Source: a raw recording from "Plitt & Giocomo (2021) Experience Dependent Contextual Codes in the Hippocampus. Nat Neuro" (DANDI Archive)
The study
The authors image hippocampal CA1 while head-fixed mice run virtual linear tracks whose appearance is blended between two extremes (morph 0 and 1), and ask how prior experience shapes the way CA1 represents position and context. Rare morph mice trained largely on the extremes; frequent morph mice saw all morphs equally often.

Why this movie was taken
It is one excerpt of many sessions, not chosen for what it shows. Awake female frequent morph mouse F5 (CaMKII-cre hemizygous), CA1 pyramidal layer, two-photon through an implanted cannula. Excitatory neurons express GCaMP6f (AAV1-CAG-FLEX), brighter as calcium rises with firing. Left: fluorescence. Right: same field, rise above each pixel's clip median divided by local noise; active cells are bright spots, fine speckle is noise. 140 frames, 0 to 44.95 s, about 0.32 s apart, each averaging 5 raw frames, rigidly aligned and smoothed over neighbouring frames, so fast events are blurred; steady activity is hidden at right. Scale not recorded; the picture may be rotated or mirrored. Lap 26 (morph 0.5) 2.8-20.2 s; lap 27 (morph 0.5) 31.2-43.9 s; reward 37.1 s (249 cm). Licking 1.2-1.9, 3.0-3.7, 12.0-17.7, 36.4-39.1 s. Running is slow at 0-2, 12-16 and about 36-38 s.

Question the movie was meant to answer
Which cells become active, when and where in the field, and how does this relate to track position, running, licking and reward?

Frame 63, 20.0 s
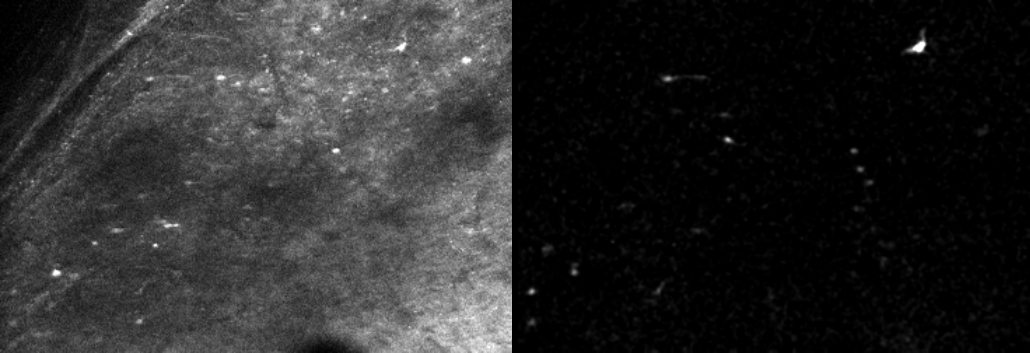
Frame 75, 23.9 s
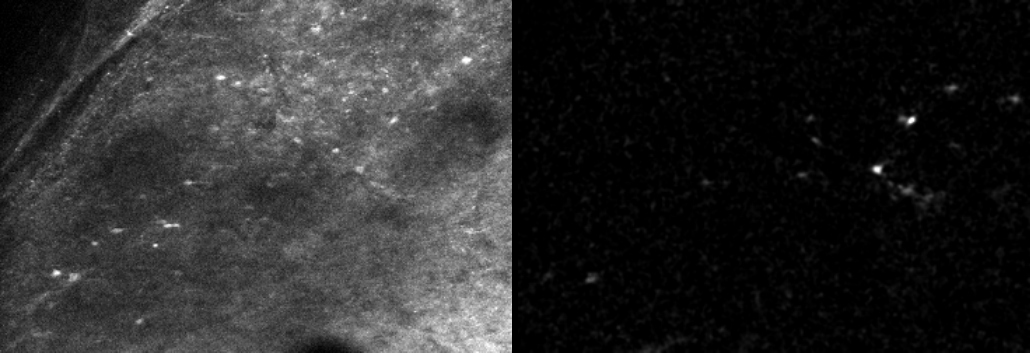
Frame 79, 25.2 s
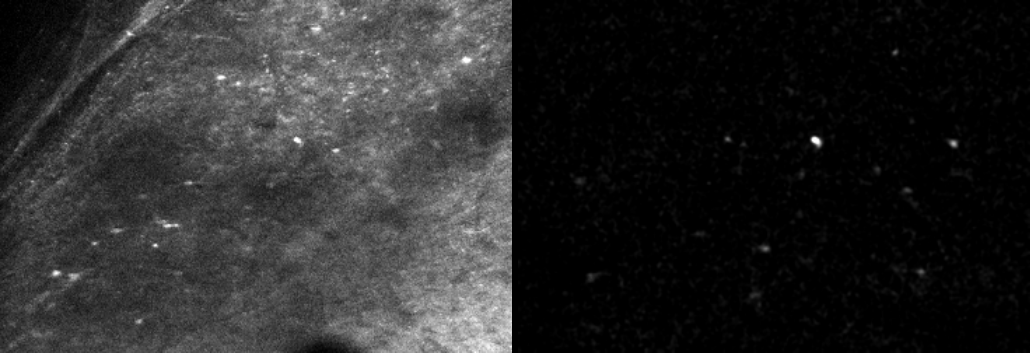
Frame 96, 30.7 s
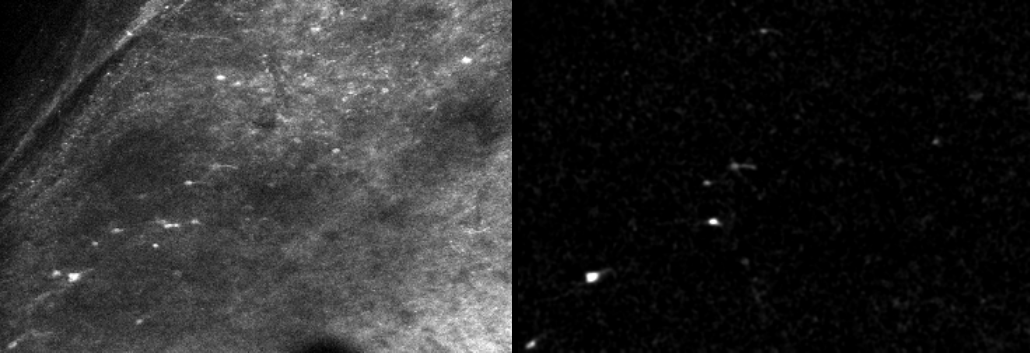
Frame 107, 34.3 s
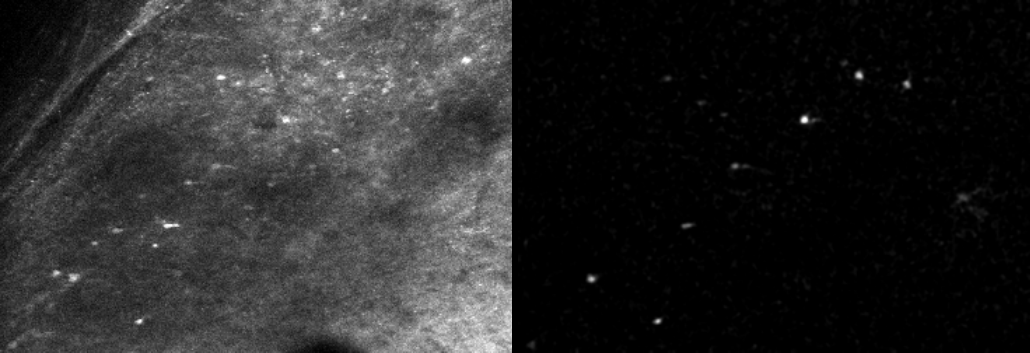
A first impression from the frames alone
Four cells recur at the end of both laps, with spacing compressed when running is faster. The branched top cell, upper-left cell, the cell just below it and the mid-left long-process cell light around both lap ends (about 19.7-20.7 s and 44.0-45.0 s). The span shrinks from about 1 s to a frame or two while speed is about twice as high. This fits distance or scene-change coding better than a fixed clock. The responses straddle the boundary, so they may represent the exit rather than a place within the track.

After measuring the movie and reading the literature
Track-end cells recur, mostly on similar-looking tracks
Four of four named brain cells lit up again at the end of the next identical virtual track, and in other recordings 5 of 9 pairs of similar-looking track ends but 0 of 8 pairs of very different ones shared a clear group of cells, which suggests known place-and-context coding near the track end, although in this mouse a general 'track is over' signal could not be ruled out.

The first reader saw four CA1 cells light at the end of both laps. That holds for 4 of 4 cells at 2 of 2 exits, in the left panel as well as the processed one. Two of the four, the branched and mid-left cells, are silent otherwise; the upper-left cell also fires mid-lap. A whole-field count finds five shared sites where about 0.9 is expected, and neither image motion nor stray light explains it.

The timing claim is weaker. Onsets span 0.91 s on the slower exit and 0.36 s on the faster, or 28 and 23 cm. This leans to distance over a clock, but it rests on the branched cell: without it the spans are 0.40 and 0.34 s. The order also changes. At other exits with broadly similar speeds the onset jitter is about 0.19 s, and jitter near that lets a clock give such a ratio about 5% of the time. Averaging and smoothing blur onsets by about a frame, and the clip stops a second after the second exit.

Does the response mark the exit itself? The direct test, the same cells at exits of dissimilar tracks, cannot be run here because both laps are morph 0.5. Other sessions give an indirect answer. Among nine pairs of exits with similar morph, five share a clear group of cells; among eight dissimilar pairs none does (mean r 0.31 and -0.01; label permutation p=0.009). In F3 two morph-1 exits share five sites and the morph-0 exit none, though laps 69 and 70 were both rewarded. That argues against a purely generic exit signal.

There is evidence against my reading too. Four of nine similar pairs fail. Four of the eight dissimilar pairs come from a session in which almost nothing repeats, so the informative contrast is four pairs in two mice. And activity matches less well along the track than at its end: in the main clip 0.17 mid-track and in the last 50 cm, against 0.41 at exit. Ordinary place coding alone would not predict this. The better account, inferred rather than shown, is context-dependent cells anchored to the track end; a generic exit signal in this mouse stays possible.

Such cells are known. A later paper from the same laboratory finds track-relative cells densest at track start and end, follows them through the teleport zone and sees fewer kept after an environment change (PMC12229899). The source paper could not be opened. A remaining lead, that cells rising after exit depend on the track just left, is based on a handful of sites and on an indicator too slow to place the firing after the exit.

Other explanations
1. Generic exit or scene-change cells. About 20%. For: onsets straddle the exit; recurrence after an unrewarded and a rewarded lap; exit match exceeds track match in the main movie (0.41 versus 0.17). Against: 0 of 8 dissimilar exit pairs recur clearly, though 4 of those are uninformative; branched rises 0.73 s before the lap 26 exit. Decisive test (same cells, dissimilar exits, same session) cannot be run on this clip.
2. Distance run rather than visual position. About 8%. Not separable here. Distance from reward alone is unlikely: lap 26 has none listed.
3. Fixed clock from exit. About 5%. For: mid-left is at +0.18 and +0.17 s, and compression rests on branched. Against: branched moves by 0.9 s.
4. Speed or acceleration. About 3%. Against: branched and mid-left are silent in other fast running at 22-28 and 30-32 s (53-60 cm/s).
5. Movement, focus or screen light. About 2%. Against: flat median and registration. Remainder (about 7%): chance or mixtures.

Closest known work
PMC12229899 (Sosa, Plitt, Giocomo 2025; opened, passages read) is nearest: same laboratory, CA1 two-photon, gray teleport zone. Track-relative cells are densest at track start and end, were examined through the teleport, and the edges rather than the teleport are said to anchor them; an environment change reduces them (21.4% to 8.4% of place cells). Same: end-anchored, environment-dependent cells. Differs: reward-switch task, no morph series. It also says a subset may encode structure shared between environments, which leaves room for some generic cells. What is left as new: at most a two-lap example and a small morph-pair comparison.
PMC11964937 (opened): activity in a 2 s dark teleport closes a ring of CA1 task states; different task.
PMC11304256 (opened): mouse CA1 'soft boundary neurons' at scene transitions; electrodes and real cue cards.
PMC10712950 (opened): time and distance cells separated by varying treadmill speed over at least 10 runs; the test that two laps cannot supply.
PMC8893323 (source paper): could not be opened.

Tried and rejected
Generic exit response across sessions: 0 of 8 dissimilar pairs recur clearly, but only 4 pairs are informative, so weakened, not rejected, for this mouse. Fixed order: not preserved. Compression as a firm result: rests on 1 of 4 cells and 2 laps. 'Ordinary place code everywhere on the track': weak in the same measurement, so narrowed to the track end. Duplicate sites: merged, conclusions unchanged. Could the processing make it? The right panel is a median-subtracted, saturating display, but all four cells also show in the left panel; 5-frame averaging and 1-2-1 smoothing blur onsets by about a frame, comparable to the 0.36 s span; excerpting ends the clip 1.05 s after the second exit, so late rises and decay there are cut. These can distort timing, not create the recurrence. Positive control: the detector recovers the four visible cells and strong matches in R3, F3, F2. Nulls reuse overlapping windows of one clip, so p values are approximate.

